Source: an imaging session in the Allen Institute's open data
# VIP cells in a mouse that barely played: a level set by the picture and a growing response to nothing

The mouse in this session was trained to lick when a picture changed. On this day it answered 6 of 322 changes. The VIP interneurons in its primary visual cortex nevertheless went on tracking the screen, and they did three things that their reputation as a general arousal signal does not readily predict.

Their level of activity depended on which familiar picture was being repeated, even in the blank gaps between flashes, with a threefold range from the highest to the lowest. Their response to a missing picture was barely present at first and grew severalfold over the hour. And their strongest sustained activity of the day came when a film began, then fell by four fifths on its second showing, although the mouse ran just as fast.

## The circuit and the experiment

VIP cells are inhibitory neurons named for the vasoactive intestinal peptide they make. Other work has shown that they mainly inhibit somatostatin interneurons, which inhibit pyramidal cells, so active VIP cells can loosen the restraint on the local circuit. Somatostatin cells inhibit them in return, and the two types have opposite tastes: strong contrast drives somatostatin cells and suppresses many VIP cells (Millman and colleagues, eLife, 2020). VIP cells also receive acetylcholine from the basal forebrain and are recruited by running (summarised by Fu and colleagues, eLife, 2015). They sit where the visual scene meets the animal's state.

Here they were imaged with the calcium indicator GCaMP6f, 175 micrometres deep in layer 2/3, in a five-month-old female, head-fixed but free to run on a disc. One of eight natural pictures flashed for a quarter of a second, with half a second of grey between flashes, and repeated typically a dozen times before another took its place. About one flash in 27 was left out. The mouse knew these pictures from 17 earlier sessions and had met omissions in four. Five minutes of grey preceded and followed the hour of flashes, and ten showings of a 30-second film ended the session. The mouse ran for 40% of the task and received only 11 drops of water, five of them free.

The field held 19 cell bodies, and six clusters of fine processes that are left out of the counts. Activity is given as percent above each cell's resting fluorescence, and differences as percentage points. A silent cell reads about 2% because of noise, and ratios of these values are not ratios of firing rates. A little screen light reached the detector, which confirmed the stimulus timing to about 30 milliseconds. Pictures are therefore compared during the grey gaps, when the screen was always the same.

## The picture sets the level of activity

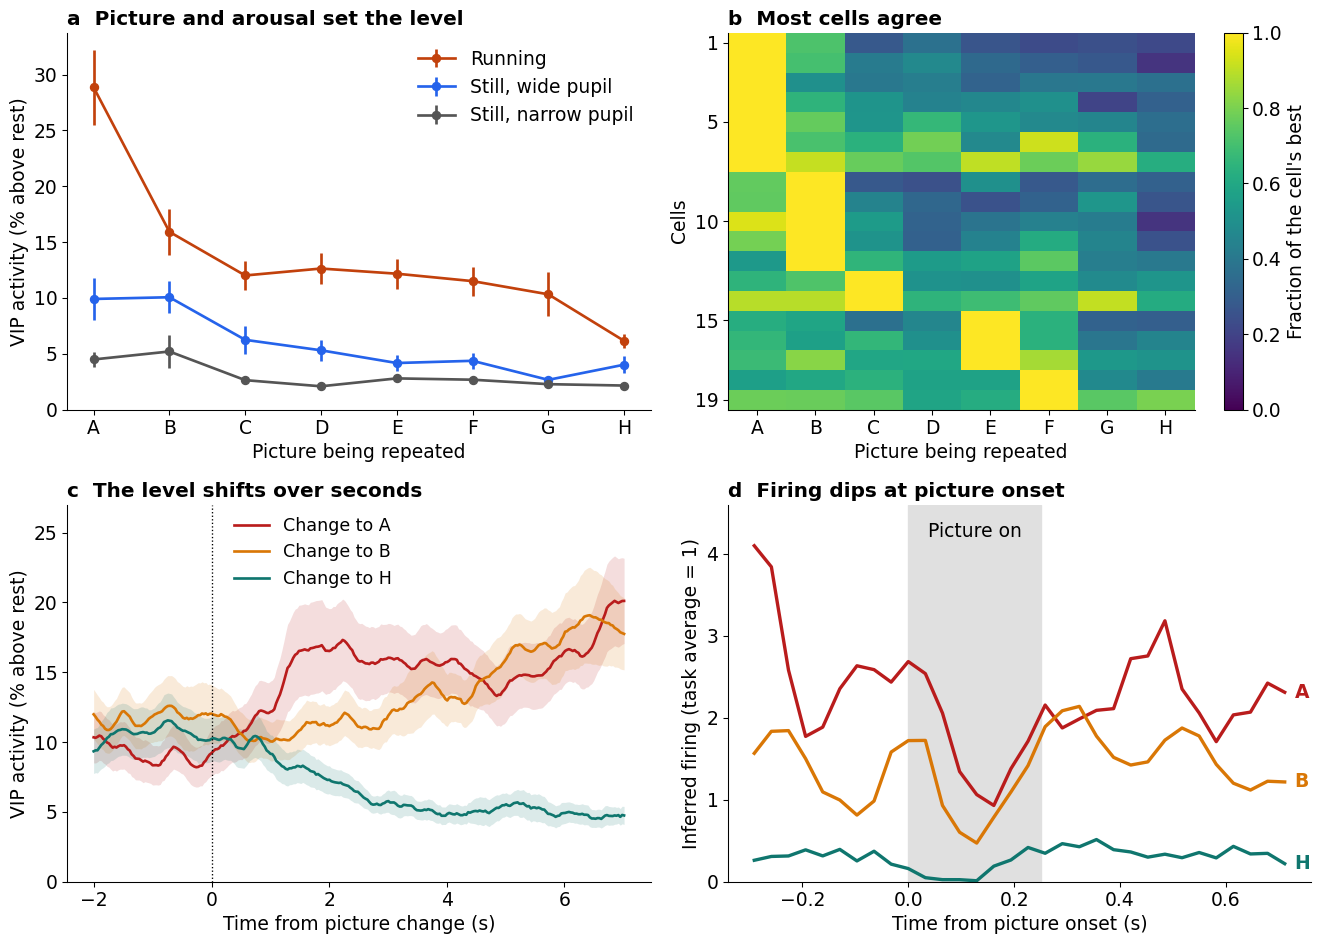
The pictures are lettered here from most to least effective. In the gaps between flashes of picture A the cells averaged 16%, and with B 13.5%. Five other pictures gave 6 to 8%, with no reliable difference among them, and H gave 4.7% (panel a separates these by behavioural state). One very bright cell supplies over a third of such averages, but without it A still gave 9.4% against 3.8% for H.

Seventeen of the 19 cells responded differently to different pictures, and they largely agreed (panel b). Twelve were most active with A or B, and twelve were least active with H. The population's profile across pictures held from the first half of the session to the second, with a correlation of 0.86. Running speed, pupil size and eye position did not differ detectably between pictures, and all 17 cells kept their preferences after allowing for running, pupil and elapsed time.

The level took several flashes to establish (panel c). After a change to A it rose within about a second and a half. After a change to H it sank over about three seconds, and with B it climbed for about six.

A high level did not mean that the flash itself excited most cells. Firing, as inferred from the calcium signal, dropped to about half its earlier rate between 0.1 and 0.2 seconds after picture onset (panel d). The dip appeared in 15 cells, eight of them clearly, and for seven of the eight pictures, including A. A minority kept a different rhythm, with five cells brightening as the picture ended.

Suppression by familiar pictures is known (Garrett and colleagues, eLife, 2020). What stands out here is how strongly the picture governs the time between flashes. This is more than the indicator's afterglow, because inferred firing late in the gap was still several times higher with A than with H. One explanation is that pictures recruit different amounts of inhibition in this patch of cortex, perhaps from somatostatin cells, and that the effect outlasts the gap. On that guess, A and B offer little contrast in the part of the visual field these cells share, and H offers a lot. The pictures themselves were not available to test this, and a picture-specific excitation after each flash would also fit.

## Arousal scales what the picture allows

Behavioural state changed the size of these differences (panel a above). When the mouse ran, A gave 29% and H 6%. When it sat still with a wide pupil, they gave 10% and 4%. When it sat with a narrow pupil, they gave 4.5% and 2%, close to silence. Many of the wide-pupil moments were brief pauses between runs, and more than five seconds after a run A gave only about 7%. Even so, the cells were no more active in a running mouse viewing H than in an alert, motionless mouse viewing A.

Picture identity alone predicted 6% of the flash-to-flash variation in population activity in held-out data, and running and pupil together predicted 13%. Adding the two influences predicted 23%, and multiplying them predicted 27%, a small advantage owed mostly to the brightest cell. Most of the variation remained unexplained, and the cells often burst together with no evident trigger.

This is what one would expect if arousal brings VIP cells near their firing threshold and visual input decides how far they cross it. The calcium indicator exaggerates high firing rates, so some of the apparent multiplication may belong to the measurement. If the cells act on their usual targets, running should release this patch of cortex from inhibition much more for some scenes than for others.

## Missing pictures drive the cells without the mouse's participation

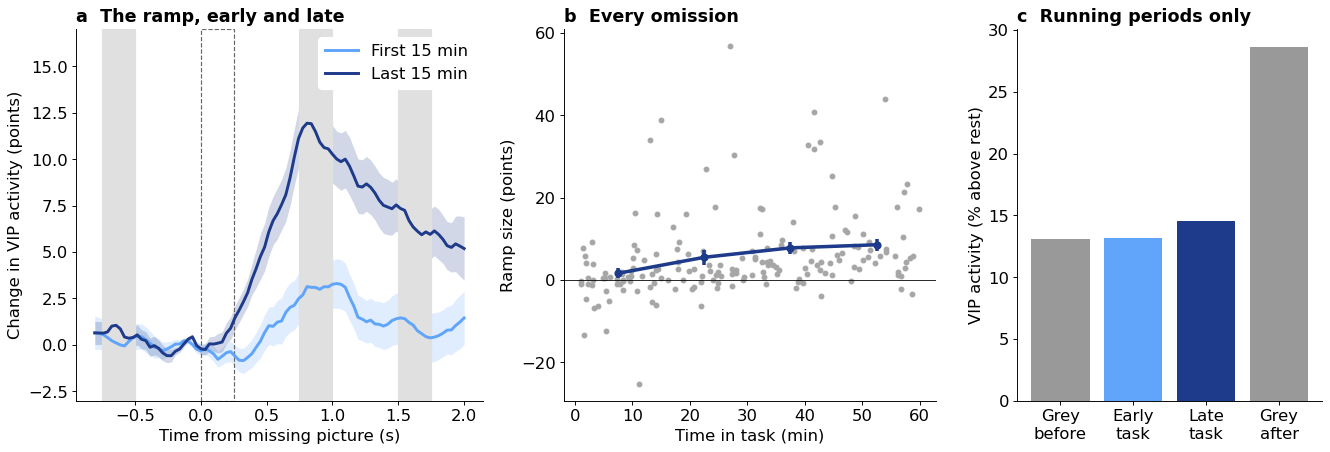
When a flash was omitted, activity began to climb about 0.3 seconds after the picture was due. It peaked at 0.84 seconds, just after the next picture arrived (panel a, where grey bars are pictures and the dashed box is the missing one). Over 177 omissions the ramp averaged 5.5 points, with a 95% interval of 4.1 to 7.0. Seventeen cells showed it, and ten still did after the strictest subtraction of the glow from surrounding processes. Three cells supplied nearly two thirds of it, while the typical cell rose by about 2 points.

The ramp is a standard feature of these cells, but here it required neither work nor movement. It was 6.5 points for the 81 omissions with no lick within half a minute, 5.6 points when the mouse was still and 5.1 when it was running. It was also erratic: the largest fifth of the responses supplied three quarters of the total.

A slow ramp that ends when the next picture arrives looks like recovery from suppression. Electrical recordings in the same task point the same way, finding that visual cortical neurons ramp straight through the moment of omission (Nitzan and Buzsáki, Science Advances, 2025). One result here fits less easily. The ramp did not depend detectably on which picture had gone missing, although the pictures set such different levels. With about 20 omissions per picture, a moderate dependence could have been missed.

## The response to a blank screen grows over the hour

In successive quarters of the task the ramp measured 1.7, 5.5, 7.8 and 8.6 points (panel b). In the first quarter it could not be reliably told from zero, so no exact ratio can be given, but the trend is firm. Ramp size and elapsed time had a rank correlation of 0.43, and 16 cells showed the growth individually, most of them weakly.

The cells were not simply becoming brighter or busier. The typical cell's resting glow above the background rose by about 8%, and the ramp also grew in the nine cells whose glow was steadiest. Activity in ordinary gaps went from 10.5% in the first quarter to 9.0% in the last. The pupil did widen over the hour and accounts for part of the trend. Allowing for pupil, running, picture and preceding activity lowered the correlation to 0.30. Among omissions with similar pupil sizes, the ramp still rose from 3.5 points in the first half to 8.3 in the second.

The long grey periods changed in the same direction (panel c). Counting only moments of running, the cells averaged 13% on the grey screen before the task, the same as during the early flashes. During the late flashes they averaged 15%, and once the flashes stopped they averaged 29%. All 19 cells were more active in the second grey period than in the first, and the elevation lasted the full five minutes. The cells now hardly needed running: they averaged 25% while the mouse stood still, against 4.5% during still moments of the task.

Arousal could explain much of the difference between the two grey periods. The pupil was about a third wider in the second, and the cells had already reached 25% during the widest-pupil moments of the first. It explains the jump at the end of the task less well, since the pupil during running widened by only 4%. The late flashes had apparently been holding the cells down.

One guess covers both results. An hour of repeated suppression may provoke a slow compensation in VIP cells or their inputs, hidden while the pictures keep coming and exposed whenever they stop. A slow rise in arousal could be hidden and exposed in the same way, or the circuit may rebuild its expectation of the rhythm each day. Fading interest fits less well. The mouse did half of its licking in the first quarter, but four of its six correct answers came in the last, and time since the last lick did not predict ramp size. In any case, 17 earlier sessions with these pictures had not left this response at a fixed strength.

## A film recruits nearly every cell, once

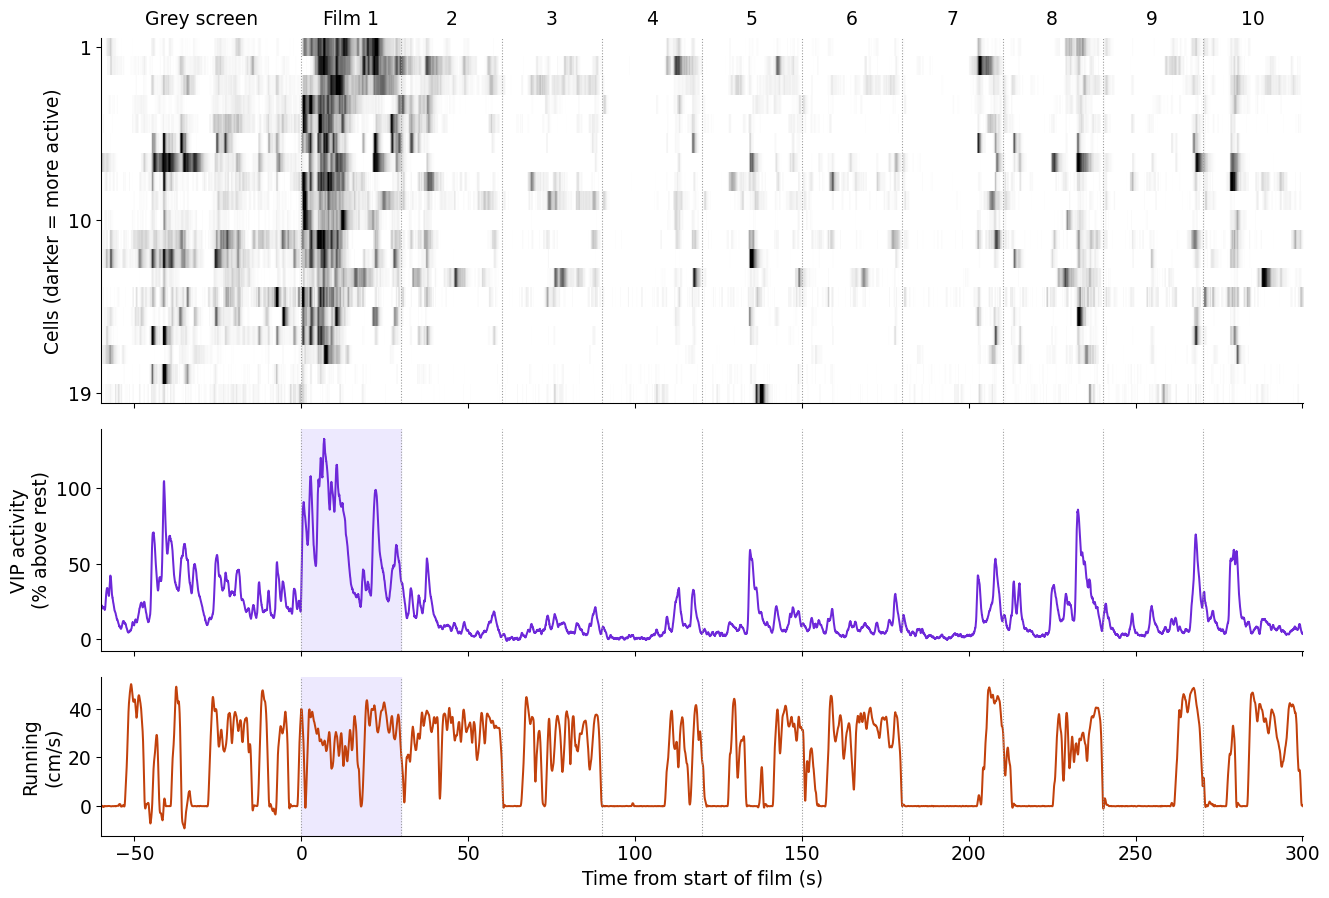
When the film began, the population rose within half a second. It averaged 66% over the first showing, up from 27% in the preceding half minute of grey. That was twice its best half minute in the whole task. Sixteen cells exceeded their own best half minute of the task, and one cell that had averaged 8% during the flashes held 226%.

On the second showing the same frames produced 13%, and the nine later showings averaged 11%, well below the grey screen just before. Eighteen cells were most active on the first. The usual signs of arousal do not explain the collapse. The mouse ran at 29 centimetres per second during the first showing and 30 during the second, and its pupil differed by 3%. Three later showings had a wider pupil than the first, and none exceeded 21%.

The film was not the only switch to cause a surge. Five minutes earlier, the first half minute of grey after the flashes had averaged 48%, also more than any half minute of the task. The start of the familiar flashes had produced only 11%, but that was an hour before, when the pupil was much narrower.

The later showings left a weak repeatable pattern, with a median correlation of 0.18 between repeats. Some of that may be behavioural, because the mouse's running also locked to the film. It halted within about a second of eight of the nine restarts, so it was evidently still watching.

Novel pictures are known to drive VIP cells where familiar ones suppress them (Garrett and colleagues, 2020). The first showing resembles that novelty response, but the mouse had probably seen this film at the end of earlier sessions. Activity was also falling midway through the first showing, before any frame had repeated. The likelier trigger is the abrupt switch to a new kind of input, met by cells that were already highly active. Such a surge could briefly open the circuit to new information. This was a single event, and it cannot separate surprise from fast adaptation to visual motion.

## Running recruits most cells, but slowly

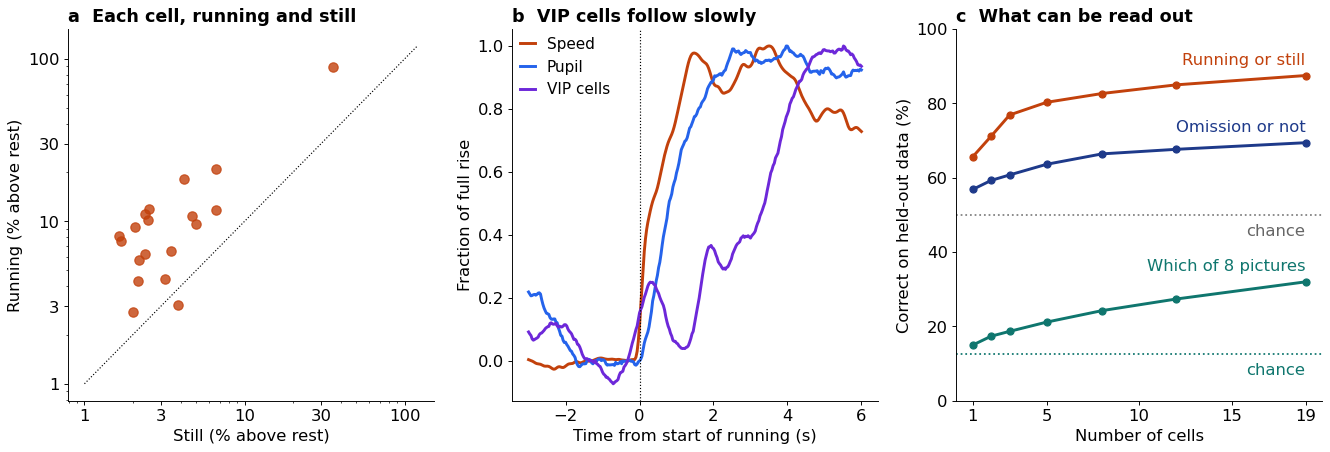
During the task, running raised the activity of 15 cells by factors of 1.8 to 4.9, left three without a reliable change and slightly lowered one (panel a). Eighteen cells were still somewhat more active in running than in stillness at matched pupil size. Sideways displacement of the brain within the image accounted for no more than 9% of any cell's variation. Speed mattered little once the mouse was moving, with a median correlation of 0.13.

The cells lagged well behind the legs (panel b). Across 24 sustained bouts, speed reached half its rise in 0.4 seconds and the pupil in 0.8, while the VIP population took roughly three, with wide variation between bouts. It gave only a small, brief rise as the mouse set off. Between the fourth and sixth seconds it had gained 5 to 11 points, depending on which bouts are counted. When the mouse stopped, activity stayed up for another two seconds. The indicator is not the bottleneck for the rise, because the same cells climb within a second during omissions.

These cells therefore seem to report a sustained active state more than movement itself. A gradual build-up of a neuromodulator, or a slow escape from somatostatin inhibition, could produce the delay. Neither was measured.

Water produced no population rise, with an average change of minus 2.6 points. Reward activates most VIP cells across the cortex in mice learning a task (Szadai and colleagues, eLife, 2022). Eleven drops, six of which interrupted a run, are weak evidence against that.

## A few cells report state, but the picture needs many

Running could be told from stillness 66% of the time from an average single cell, 80% from five cells and 88% from all 19, where chance is 50% (panel c above). The best single cell reached 82%. This redundancy fits a shared input: pairs of cells correlated at 0.32 on average, and one common fluctuation carried 38% of their variation.

Picture identity was harder. A single grey gap identified the picture 15% of the time from one cell, 21% from five and 32% from all 19, against a chance level of 12.5%, and accuracy was still climbing. It reached 41% when the mouse ran and fell to 17% when the mouse was still with a narrow pupil. The population average alone gave only 15%. So although the cells broadly agree, much of what they convey about the picture lies in their disagreements.

Single omissions could be told from ordinary flashes 69% of the time. Picture changes, the events the mouse had been trained to report, were detected only 55% of the time, barely above the 50% of chance. A change added at most about one point to any cell's activity, and the population did not rise.

Two cells showed no preference among the pictures and little response to omissions. One of them responded strongly to the first film. The other, only weakly active, was the single cell that did not favour the first showing, although it too became more active on the grey screen after the task. Entirely silent cells would probably have escaped detection.

## What this session suggests

These results come from 19 cells in one disengaged mouse, with no record of their inputs or targets. Within those limits, VIP activity depended on the animal's state, on the picture of the last few seconds and on how far the session had advanced. Whether that slow change came from the hour of stimulation or from drifting arousal remains open. At similar running speeds the same cells could average 6% or 66%, depending on what was on the screen and what had come before. If they release pyramidal cells from inhibition as other work indicates, the visual scene and its recent history have a large say in when that release happens.

